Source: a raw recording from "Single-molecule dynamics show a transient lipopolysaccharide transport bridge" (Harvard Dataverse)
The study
The authors label one subunit of the machine at a time (LptA, B, C, D or E), which carries LPS from the inner to the outer membrane, and film single molecules in bacteria (inferred to be live Escherichia coli), untreated or with altered LptC or LPS synthesis.

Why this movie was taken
It is one of many Figure 1 recordings, at the 0.1 s frame time used for tracking. Here LptB, the cytoplasmic ATPase of the inner-membrane complex, is labelled (yellow to white; tag and dye unknown). Cells are untreated, with no recorded stimulus. TIRF lights only the cell side next to the coverslip. Blue is one inverted phase-contrast still taken about 78 s earlier and repeated in every frame; it cannot show change and may be slightly offset. Single panel: 150 frames, 0.10 s apart (0 to 15.2 s), the start of a 51 s recording; a spot-rich 30.7 µm crop, 0.080 µm per pixel, lightly smoothed, static background subtracted, fixed contrast with saturation, no bleach or drift correction. Spots may vanish by bleaching, blinking or leaving the lit zone; some may be dye on the glass.

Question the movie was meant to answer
How do individual labelled LptB spots behave over time, in position and in persistence?

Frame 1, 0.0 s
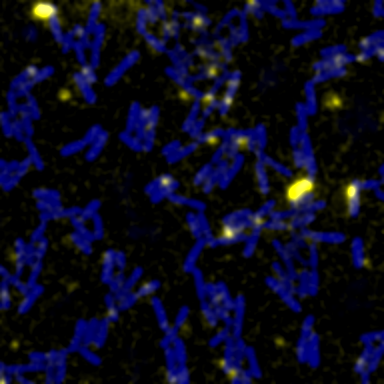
These bacteria, inferred to be E. coli, must carry LPS from the inner membrane, where it is made, to the cell surface. From other work, a dimer of LptB sits on the cytoplasmic face of the inner membrane beneath LptF and LptG. Its ATP binding and hydrolysis drive LPS extraction from the membrane, and LPS then passes through LptC and a periplasmic bridge of LptA to LptD/E in the outer membrane. LptB cannot touch the outer membrane itself, so its motion should report its complex: an unbridged LptB₂FGC could drift in the inner membrane, while one docked through LptA to slow-moving LptD/E should stay put. Free cytoplasmic LptB would move too fast to form a sharp spot in 0.1 s.

At the start, labelled LptB is sparse. Some cells carry one or a few compact foci, along their sides or near their ends, while many show none or only a faint haze, which could be LptB blurred by motion, out-of-focus label or cell background. Several spots lie in cell-free gaps and are probably dye on the glass. The few saturated bodies are too bright for single molecules, perhaps heavily labelled damaged cells or aggregates. A single frame cannot separate anchored from mobile LptB; persistence in the coming frames can.

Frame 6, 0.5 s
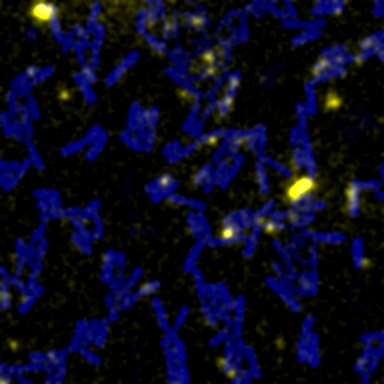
LptB already shows two kinds of behaviour within half a second. Several foci over cells hold their place in every frame, including one on a small cell cluster near the centre and a brighter one at the edge of the cluster below it. Staying put is what a complex docked to the outer membrane through LptA would do, but half a second is too short to exclude slow drift, and label stuck on the glass between cells is equally still.

Other signals are brief. In one cluster a focus weakens and smears within a few frames; in another, one appears at 0.1 s and is gone by 0.5 s; and a new focus appears beside a persistent one by 0.3 s. These could be undocked LptB₂FGC moving through the inner membrane, or blinking and bleaching. The very bright focus in the rod-shaped cell beside the saturated body dims sharply within 0.1 s, leaving signal along the cell, so it probably held several labels.

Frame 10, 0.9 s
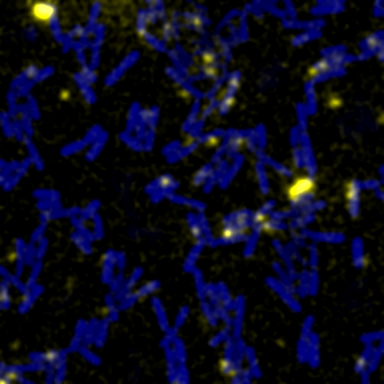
LptB's two behaviours separate a little further. The foci in the small central cell cluster and at the edge of the cluster below still hold their places after 0.9 s. An inner-membrane complex diffusing at roughly 0.05 µm²/s, a guessed but plausible rate, would typically wander about 0.4 µm in that time, so their stillness modestly favours complexes held by a bridge to LptD/E. Equally still spots in cell-free gaps keep adherent dye a live alternative.

In the cluster holding the edge focus, another LptB focus brightens at 0.6 s, lies perhaps 0.3 µm away at 0.8 s, then weakens and blurs, while a neighbour strengthens beside it. This could be an undocked LptB₂FGC drifting in the membrane, but two blinking molecules with overlapping images would look similar.

New signals keep arriving: one focus at a cell-cluster edge strengthens by 0.7 s and stays, and two more appear elsewhere only at 0.9 s. They may be slowing, entering the lit zone or recovering from a dark state; the latest two need more frames.

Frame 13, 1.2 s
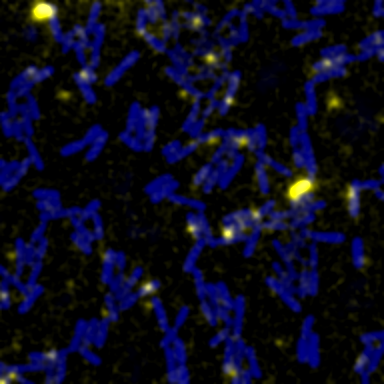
The small central cell cluster loses its long-held LptB focus: it weakens at 1.0 s and is gone by 1.1 s, without visibly moving and with no replacement elsewhere in that cluster. This fits a stationary label bleaching or going dark. Undocking into fast motion would also erase a focus, so the loss does not show that the LptA bridge broke. The focus at the edge of the cluster below still holds after 1.2 s, and remains the better candidate for a docked complex.

In that same lower cluster, a neighbouring LptB focus shifts steadily one way by roughly 0.4 µm over 0.3 s and dims. This would suit an LptB₂FGC complex drifting in the inner membrane, though a fading second label beside it could also pull the apparent position.

Elsewhere LptB foci sharpen near a cell end and in two other cell groups by 1.2 s, perhaps as labels slow or recover from dark states; how long they last will be more telling than their arrival.

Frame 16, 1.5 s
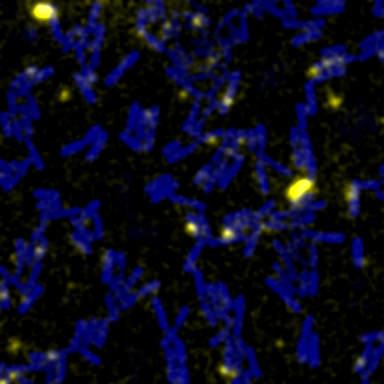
LptB's longer-lived and shorter-lived foci keep separating. The edge focus in the cluster below the centre has now held its place for 1.5 s, and another on a cell side in the upper group also stays put through this interval. Both remain candidates for complexes docked through LptA to LptD/E, although spots in cell-free gaps are just as still.

The focus that had sharpened near a cell end fades over 0.2 to 0.3 s with no clear onward track, and one on the upper side of the lower cluster is lost by about 1.4 s. Such brief residence would suit LptB₂FGC pausing and then moving too fast to image sharply, but bleaching or blinking explains it equally well. One focus in the middle group weakens at 1.3 s, recovers at 1.4 s in nearly the same place, then weakens again, so dimming alone cannot be read as undocking.

A focus appears at a cell-group edge only at 1.5 s; its origin is unresolved.

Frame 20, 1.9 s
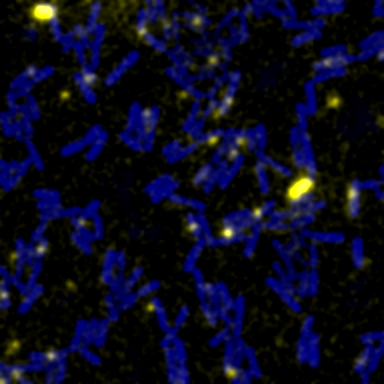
One cell group in the middle of the field now holds mobile and stationary LptB side by side. A focus there strengthens by 1.7 s, then shifts roughly 0.4 µm in one direction by 1.9 s, while a neighbour less than 2 µm away stays put. Stage drift would move both, so the pair favours local motion, probably an undocked LptB₂FGC drifting in the inner membrane beside a complex held through LptA to LptD/E. Alternating blinking neighbours remain possible: near the lower edge, two adjoining foci become one and give a similar apparent shift.

The edge focus in the cluster below the centre has held its place for 1.9 s, its case for docking strengthened but not proven. On adjacent cells a bright focus dims by 1.7 s without leaving its position, as when one of several labels bleaches. LptB also sharpens at the other side of that lower cluster from 1.7 s and stays there through 1.9 s.

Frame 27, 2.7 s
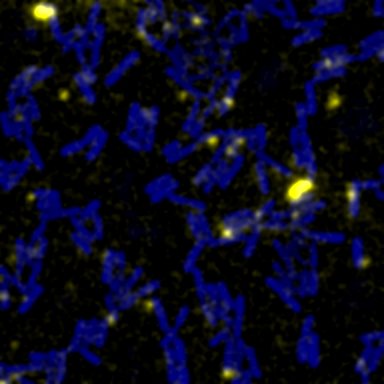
LptB now shows its clearest move-then-stop so far. Beside a narrow cell at the end of a lower group, a faint focus appears at 2.0 s, travels about 1.1 µm along the cell to its tip by 2.6 s, and sharpens as it slows. An LptB₂FGC complex drifting in the inner membrane would be dimmed by its own motion and brighten once captured by an LptA bridge or held at the pole. The intermediate positions make two blinking labels a weaker explanation.

The edge focus of the cluster below the centre keeps its place and essentially its brightness at 2.7 s; at the diffusion rate guessed earlier, it would typically have wandered about 0.7 µm. This strengthens the case for a complex held through LptA to LptD/E, though spots in cell-free gaps persist too.

A focus on the adjacent cells holds through 2.6 s, then is absent at 2.7 s without drifting first. Bleaching or a dark state explains this most simply, with release into fast motion possible. In the upper group, one of two neighbouring foci vanishes by 2.4 s while the other remains. The middle group's foci fluctuate in brightness but barely move after 1.9 s, so the earlier drift there either stopped or was partly blinking neighbours.

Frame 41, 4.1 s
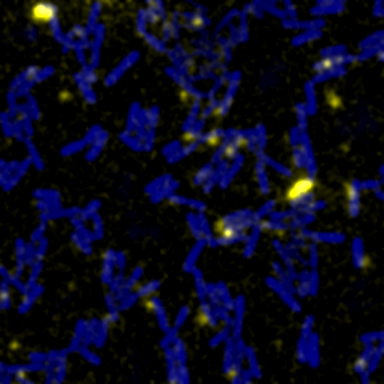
LptB foci now go dark and return at the same site, so a vanished focus is weak evidence of undocking. Beside the long-held edge focus in the cluster below the centre, a second focus appears by 2.8 s, is lost at 3.4 s and is back by 4.1 s. The small central cluster's focus, dark since 1.1 s, relights weakly in its old place at 3.4 to 3.5 s. Another, on the side of the cell chain above the saturated body, is clear at 3.4 s, absent at 3.6 s and present again at 3.9 s. A still label that blinks explains these most simply; successive LptB₂FGC complexes docking at one LptA–LptD/E site is possible.

The edge focus and three foci in the middle group hold through 4.1 s, favouring tethered complexes, though spots off the cells persist equally well.

Lower in the field, a focus appears on a short cell at 3.4 s, moves about 0.7 µm along it by 3.7 s, rests there until 3.9 s and is gone by 4.1 s. The spot beside the next cell's tip, less than 2 µm away, stays put, which excludes stage drift. An LptB₂FGC complex drifting in the inner membrane and pausing fits this well. Another focus, in the cluster below the centre, is sharp only at 3.8 to 3.9 s and may be a brief dye emission.

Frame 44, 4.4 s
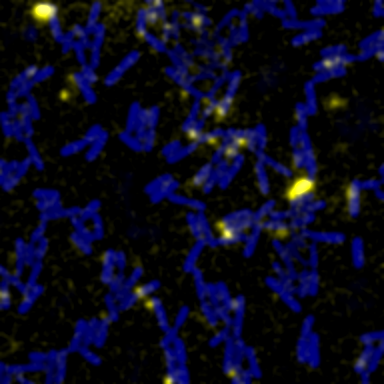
LptB again shows a shifting focus beside a still one. At the left end of the middle group, a focus moves steadily one way from 4.1 to 4.4 s, by roughly 0.4 µm, while its neighbour about 2 µm away barely moves, which rules out stage drift. An undocked LptB₂FGC drifting in the inner membrane fits well, but two overlapping labels changing in brightness could mimic it. Another focus in that group fades at 4.3 s and brightens in place at 4.4 s, so flicker alone is no sign of release.

In the cluster below the centre, the edge focus still holds, and its returned neighbour sharpens at 4.2 s and stays put, as two docked complexes or two still labels would. Near the cell tip lower in the field, LptB signal returns from 4.2 s at about the site lost by 4.1 s, making blinking or renewed docking likelier than departure there. Two other foci, beside an isolated cell and at a lower cell group, fade without visible onward tracks.

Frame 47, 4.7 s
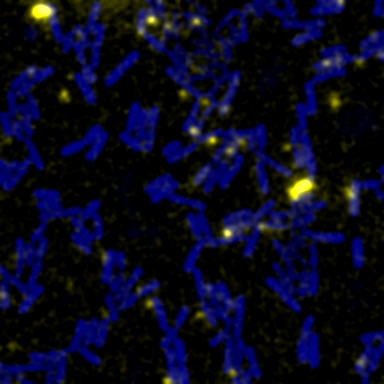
LptB's stable foci hold while several neighbours switch off in place. In the cluster below the centre, the edge focus is still there at 4.7 s, but its returned neighbour is lost by 4.5 s. On the short cell lower in the field, the restored focus fades again by 4.6 s, while the spot beside it persists. Both sites have now gone on, off, on and off, which suits a still label that blinks or complexes docking repeatedly at one LptA–LptD/E bridge. The short cell's focus moved before it first settled, so a simple fixed blinker fits less well there.

In the middle group, the focus that had been drifting advances about another 0.3 µm by 4.5 s, then stays within about 0.2 µm to 4.7 s. An LptB₂FGC complex captured by a bridge would halt this way, but so might an overlapping label settling, and 0.2 s is too short to decide. Another focus there holds its place, then drops sharply at 4.7 s, as bleaching or a dark state would produce.

LptB signal brightens in the upper group at 4.7 s; one frame cannot show whether it has arrived or reactivated.

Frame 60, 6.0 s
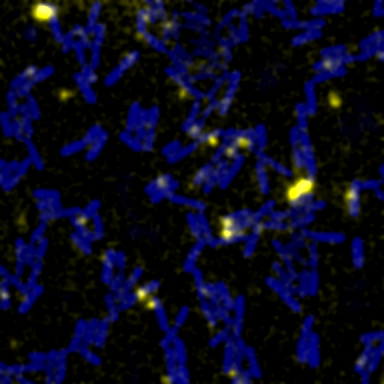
LptB's stable sites outlast their flicker. In the cluster below the centre, the edge focus dims by about a quarter at 5.8 s but recovers by 6.0 s in the same place, as a blinking label or several labels at one fixed site would look. After 6 s without clear displacement, a complex tethered through LptA to LptD/E remains the favoured reading, though spots in cell-free gaps are still there too. A second focus sharpens about 0.9 µm away on the same cluster, and its partner's continued presence argues against one molecule having jumped.

The middle group's drifting focus has stopped: it stays within about 0.1 µm from 4.6 to 5.9 s before weakening. Drift followed by 1.3 s of stillness is what capture of an LptB₂FGC complex by an LptA bridge would produce.

On the short cell lower in the field, LptB reappears by 5.2 s and strengthens through 6.0 s near its earlier resting place, as a retained label or renewed docking would.

In the upper group, the focus bright from 4.7 s lasts about a second and shifts roughly 0.5 µm as it fades by 6.0 s, suggesting release into motion. Its neighbour, still since 0.0 s, ends in place by 5.9 s, as bleaching would look. The small central cluster shows a focus again at 6.0 s, so its origin is open.

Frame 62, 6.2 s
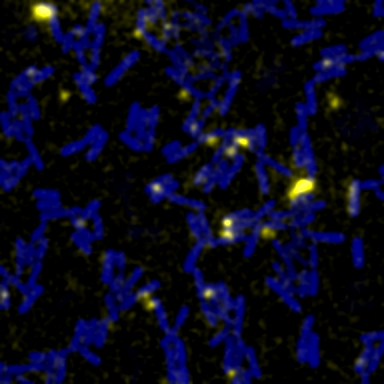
LptB moves within the small central cluster while its neighbours stay put. The focus there sharpens and shifts in one direction over both frame steps, by roughly 0.6 µm in 0.2 s. The middle group's foci and the pair on the cluster below hold their places, which excludes stage drift. An undocked LptB₂FGC drifting in the inner membrane fits well, although a second label brightening as the first fades could mimic so short a track.

On the isolated rod cell near the saturated body, a side focus lasts through 6.1 s and is gone at 6.2 s, leaving weak signal along the cell. LptB released into fast motion could look like this, but so could bleaching that exposes haze already there.

On the short cell lower in the field, the restored focus dims and slides roughly 0.3 µm along the cell beside its unmoving neighbour, as a complex leaving its site would, though a second label taking over is possible. Two foci sharpen at 6.1 s and remain at 6.2 s: one in a lower cell group, and one at the margin of the cells to one side of the pair, possibly off-cell dye.

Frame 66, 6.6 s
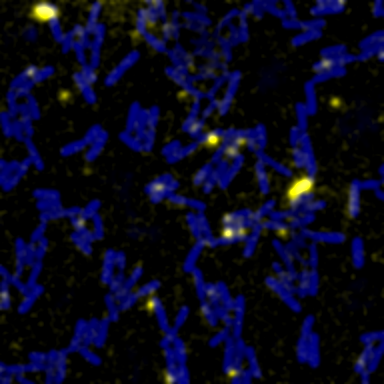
LptB gains a second label at the cell junction in the middle group: its long-held focus, steady until 6.4 s, rises to almost twice its brightness by 6.6 s with little displacement. Another complex docking beside the first, or a dark label there waking, would look the same; each LptB₂FGC carries two LptB, so one complex could also hold both labels.

In the small central cluster, LptB has stopped where its apparent drift ended: from 6.2 to 6.6 s the focus stays within about 0.2 µm. An LptB₂FGC complex captured by an LptA bridge to LptD/E would halt like this, but so would a still label that had brightened as another faded.

In the cluster below, one of the paired LptB foci fades from 6.5 s, its remaining signal lying about 0.4 µm off at 6.6 s, while its partner stays bright. A third emerges about 1 µm from that partner by 6.5 s. Independent behaviour suggests separate labels, perhaps separate complexes.

The marginal focus all but vanishes by 6.3 s, and signal then strengthens roughly 1.3 µm away by 6.6 s. With that gap, two blinking emitters are likelier than one slow membrane complex. The short cell's focus is lost by 6.5 s, about half a micrometre from where it had rested, and the recent lower-group focus is also gone by then.

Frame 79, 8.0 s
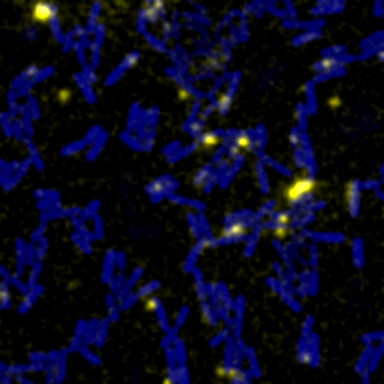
LptB in the small central cluster has now stayed within about 0.2 µm for 1.8 s since its apparent drift ended. Free membrane diffusion would rarely look so still, so capture by an LptA bridge to LptD/E remains plausible, as does a label that never moved.

In the cluster below, the long-held edge focus keeps its place through 7.5 s, then nearly disappears by 7.8 s while a focus about 1 µm away peaks. That neighbour was already visible beside it, so this is not one complex jumping; bleaching or a dark state explains the loss best, with undocking possible.

At the marginal site, LptB appears by 7.3 s, shifts roughly 0.5 µm, then holds from 7.5 to 8.0 s, as a drifting complex being captured would. It coexists with the other marginal focus about 1 µm away, supporting separate emitters.

A focus near the end of a small lower cell group holds from 7.0 s. LptB also brightens near one end of an isolated rod by 7.8 s.

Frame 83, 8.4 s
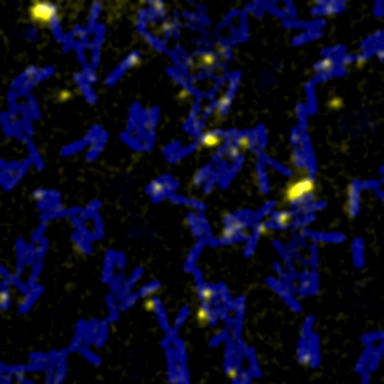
LptB in the cluster below the centre loses its sharp focus after brief movement. The bright focus there shifts by roughly 0.4 µm up to 8.2 s while dimming, then breaks into weaker patches by 8.4 s. An LptB₂FGC complex released into membrane diffusion would blur this way, but several overlapping labels fluctuating separately may fit better. The small central cluster's focus holds still for a further 0.4 s (2.2 s in all), which rules out stage drift and keeps capture by an LptA bridge plausible.

In the cell group further down, two LptB foci about 1.7 µm apart sharpen together at 8.3 s and stay at 8.4 s. Their shared timing is probably chance, and arrival cannot be separated from reactivation.

The lower marginal focus fades in place and is gone at 8.4 s, as bleaching would produce. A focus at a cell tip disappears at 8.2 s and returns at the same site by 8.4 s, again favouring a retained, blinking label over undocking.

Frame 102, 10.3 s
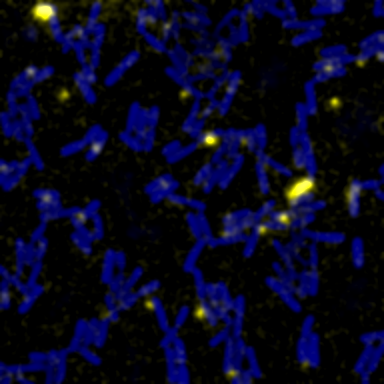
LptB shows both endings in place and renewed motion. In the middle group the brightest focus holds at 10.3 s, while a neighbour is lost by about 10.0 s and another nearly so by 10.3 s. Neither drifts first, so bleaching or dark states explain these losses most simply, though fast undocking would look the same. A focus in the upper group instead shifts about 0.5 µm from 8.3 to 9.0 s before vanishing by 9.3 s, more like a complex in motion.

At the end of a cell group to the left, LptB stays put until 9.0 s, advances about 0.7 µm through intermediate positions by 9.7 s, then rests again to 10.3 s. LptB₂FGC leaving one LptA bridge, drifting and being captured by another would look like this, and the intermediate positions argue against two labels simply exchanging.

In the small central cluster, LptB that had stayed put for about 2.7 s is gone by 9.0 s. Signal returns at 9.8 to 10.0 s some 0.6 to 0.8 µm away, near the site lit during the first second. Two separate sites in this cluster fit better than one fixed blinking label.

On an isolated cell pair, a focus present by 8.7 s settles by 8.9 s and stays. Another, at the edge of a lower group, has been still since 8.4 s. Off-cell spots are equally persistent, so stillness alone is not proof of docking.

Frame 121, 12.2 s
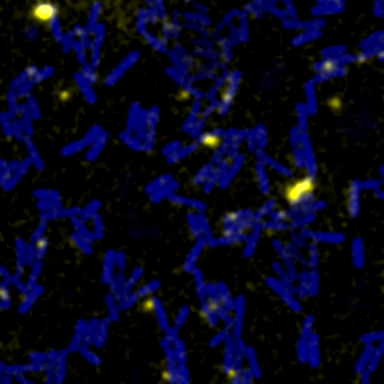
LptB's long-lived foci continue to end in place. In the middle group, the bright neighbour of the junction focus relights at 10.4 to 10.5 s and is then dark for the rest of this interval, having been at one site, with flicker, since 0.0 s. In the cell group beside the saturated body, the bright focus stays within about 0.1 µm through 11.2 s and is gone by 11.6 s; its neighbour about 2 µm away was already lost by 10.6 s. The isolated cell pair's focus also holds through 10.9 s and is absent by 11.2 s. Losing a still, sharp focus suits bleaching or a dark state, though LptB₂FGC released into fast motion would look the same.

New sites hold too. A focus on the cells to the left appears by 10.6 s and remains within about 0.2 µm through 12.2 s, much as docking through LptA to LptD/E predicts. A focus lost nearby by 10.6 s lay over 3 µm away, too far for slow membrane diffusion to link them.

In the small central cluster, LptB shifts perhaps 0.4 µm before vanishing by 11.2 s, weakly suggesting mobility. LptB signal at 12.2 s along an upper-group cell is too new to interpret, and off-cell spots still persist.

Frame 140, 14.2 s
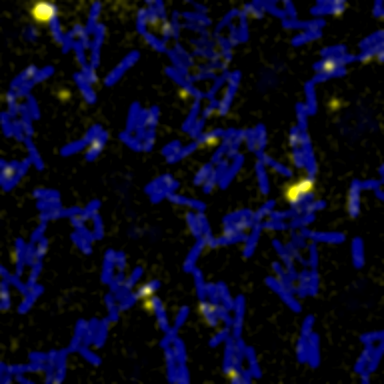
LptB again shows both brief and lasting residence. On the upper-group cell, signal concentrated at one end at 12.2 s spreads along the cell by 12.5 s and is only haze by 12.9 s. That suits LptB₂FGC moving in the inner membrane, though several flickering labels could look similar. In the lower middle group, LptB sharpens at 12.9 s, then weakens into diffuse signal, as mobile complexes would.

The bright focus at the cell junction above the small central cluster resolves into two about 0.8 µm apart from 12.6 to 13.0 s. One is then lost, leaving roughly the brightness this site had before its rise at 6.6 s. Two LptB in a single LptB₂FGC could not lie that far apart, so this junction held separate complexes, of which one may have drifted away before bleaching or leaving.

Formerly occupied places light up again. The small central cluster glows near its first site at 12.3 to 12.8 s. By 13.6 s foci return on the bent cell pair, about 0.3 µm from the place vacated at 11.0 s, and on the short cell beside the lower tip, near where LptB was last seen at 6.4 s. Both stay within about 0.1 µm through 14.2 s, the second 1.1 µm from a spot that persists throughout. Renewed docking through LptA to LptD/E or a waking label would fit.

The focus on the left-hand cells is lost by 12.9 s without visible drift, so bleaching or a dark state is the simplest reading.

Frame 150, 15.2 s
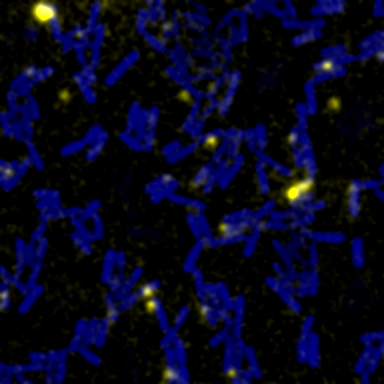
LptB ends this stretch as it began, with short stays beside long ones. In the cell group left of centre, a focus appears at 14.4 s, stays within about 0.4 µm through 15.0 s and is gone at 15.2 s; the bent cell pair's focus fades near its site from about 14.9 s. Both could be LptB₂FGC complexes leaving an LptA bridge, but bleaching or a dark state needs less assumption. Another focus, on a cell further down, arrives by 14.7 s and holds.

The focus on the short cell beside the lower tip stays bright and within about 0.1 µm, having now lasted 1.8 s, as a docked complex would. Its persistent neighbour dims between 14.7 and 15.0 s, then recovers within about 0.3 µm, as a blinking label would; the cell-junction focus also holds. At one end of the lower middle group, LptB returns near the same place after weakening, again suggesting a retained site. The small central cluster's faint new signal is unresolved.

Over 15 s, some LptB behaves as if tethered and some as if mobile, but a few equally persistent off-cell spots and blinking keep docking times unsettled.

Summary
E. coli must move LPS from the inner membrane to the cell surface. From other work, LptB's ATPase activity powers extraction by LptB₂FGC, and an LptA bridge connects that complex to LptD/E in the outer membrane (PMC8727689). A bridged complex should stay put, whereas an unbridged one should drift; in another system, linking the inner-membrane protein TolA to outer-membrane proteins stopped its free movement (PMC5852019).

Both kinds of behaviour appeared here, without any stimulus. A cell-junction focus in the middle of the field remained at nearly one site through 15.2 s, carrying a second label from 6.6 to about 13 s. The edge focus below the centre held until about 7.6 s. Other foci lasted under a second. Some moved 0.4 to 1.1 µm while neighbours stayed still (2.0 to 2.6, 4.1 to 4.5, 6.0 to 6.2, 7.3 to 7.5 and 9.0 to 9.7 s), and several then held for about 1 to 4 s. Some signals spread into haze along cells (12.5 to 12.9 s). Many foci ended without moving first, and several sites went dark and relit. Still foci probably include docked complexes, but the movie shows neither LptA nor LptD/E.

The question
Partly answered. LptB foci range from fixed ones lasting seconds to brief or shifting ones. The stillest move only about 0.05 to 0.09 µm in 1 s, no more than dye in cell-free gaps, whereas free drift at the guessed 0.05 µm²/s would give about 0.45 µm. About a third of tracks lasting at least 1 s are nearly this still; the rest form a continuum up to about 0.6 µm per half second, partly inflated by switching between neighbouring labels. Such tracks are roughly twenty times denser on or beside cells than in gaps, so glass-bound dye explains few of them, though perhaps some of those lasting the whole 15 s. Docking times cannot be read, because bleaching or blinking ends or interrupts foci. Fast-moving LptB would be blurred, so its share is unknown.

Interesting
First, LptB signal returns to particular places. The small central cluster's first site (0.0 to 1.0 s) relights at 3.4, about 9.9 and 12.3 to 12.8 s, although another site 0.8 µm away is occupied from 6.2 to 8.9 s. Successive complexes docking at one lasting bridge, or a blinking label, could do this. Confidence in reuse is low. Co-imaging LptD and comparing relighting in fixed cells would test it.

Second, LptB repeatedly moves, then stops: along a narrow cell to its tip (2.0 to 2.6 s), in the middle group (still from 4.6 to 5.9 s), in the small central cluster (still from 6.2 to 8.9 s) and beside the saturated body (still from 7.5 to 11.2 s). Capture by an LptA bridge is a natural reading. Confidence that some LptB moves and stops is moderate; that LptA causes the stops, low to moderate. Faster tracking of sparser labels, with LptA depleted or its contact with LptC disrupted, should reduce such stops if capture causes them.

Third, a few cells keep haze along their length, notably the rod near the saturated body after its bright focus dims, while most stay dark; that rod's signal falls by about 40% over the movie. Those cells may hold more mobile LptB, or only more label or autofluorescence. The difference is clear, its cause is not. Unlabelled and dye-only controls, plus millisecond exposures, would separate these.

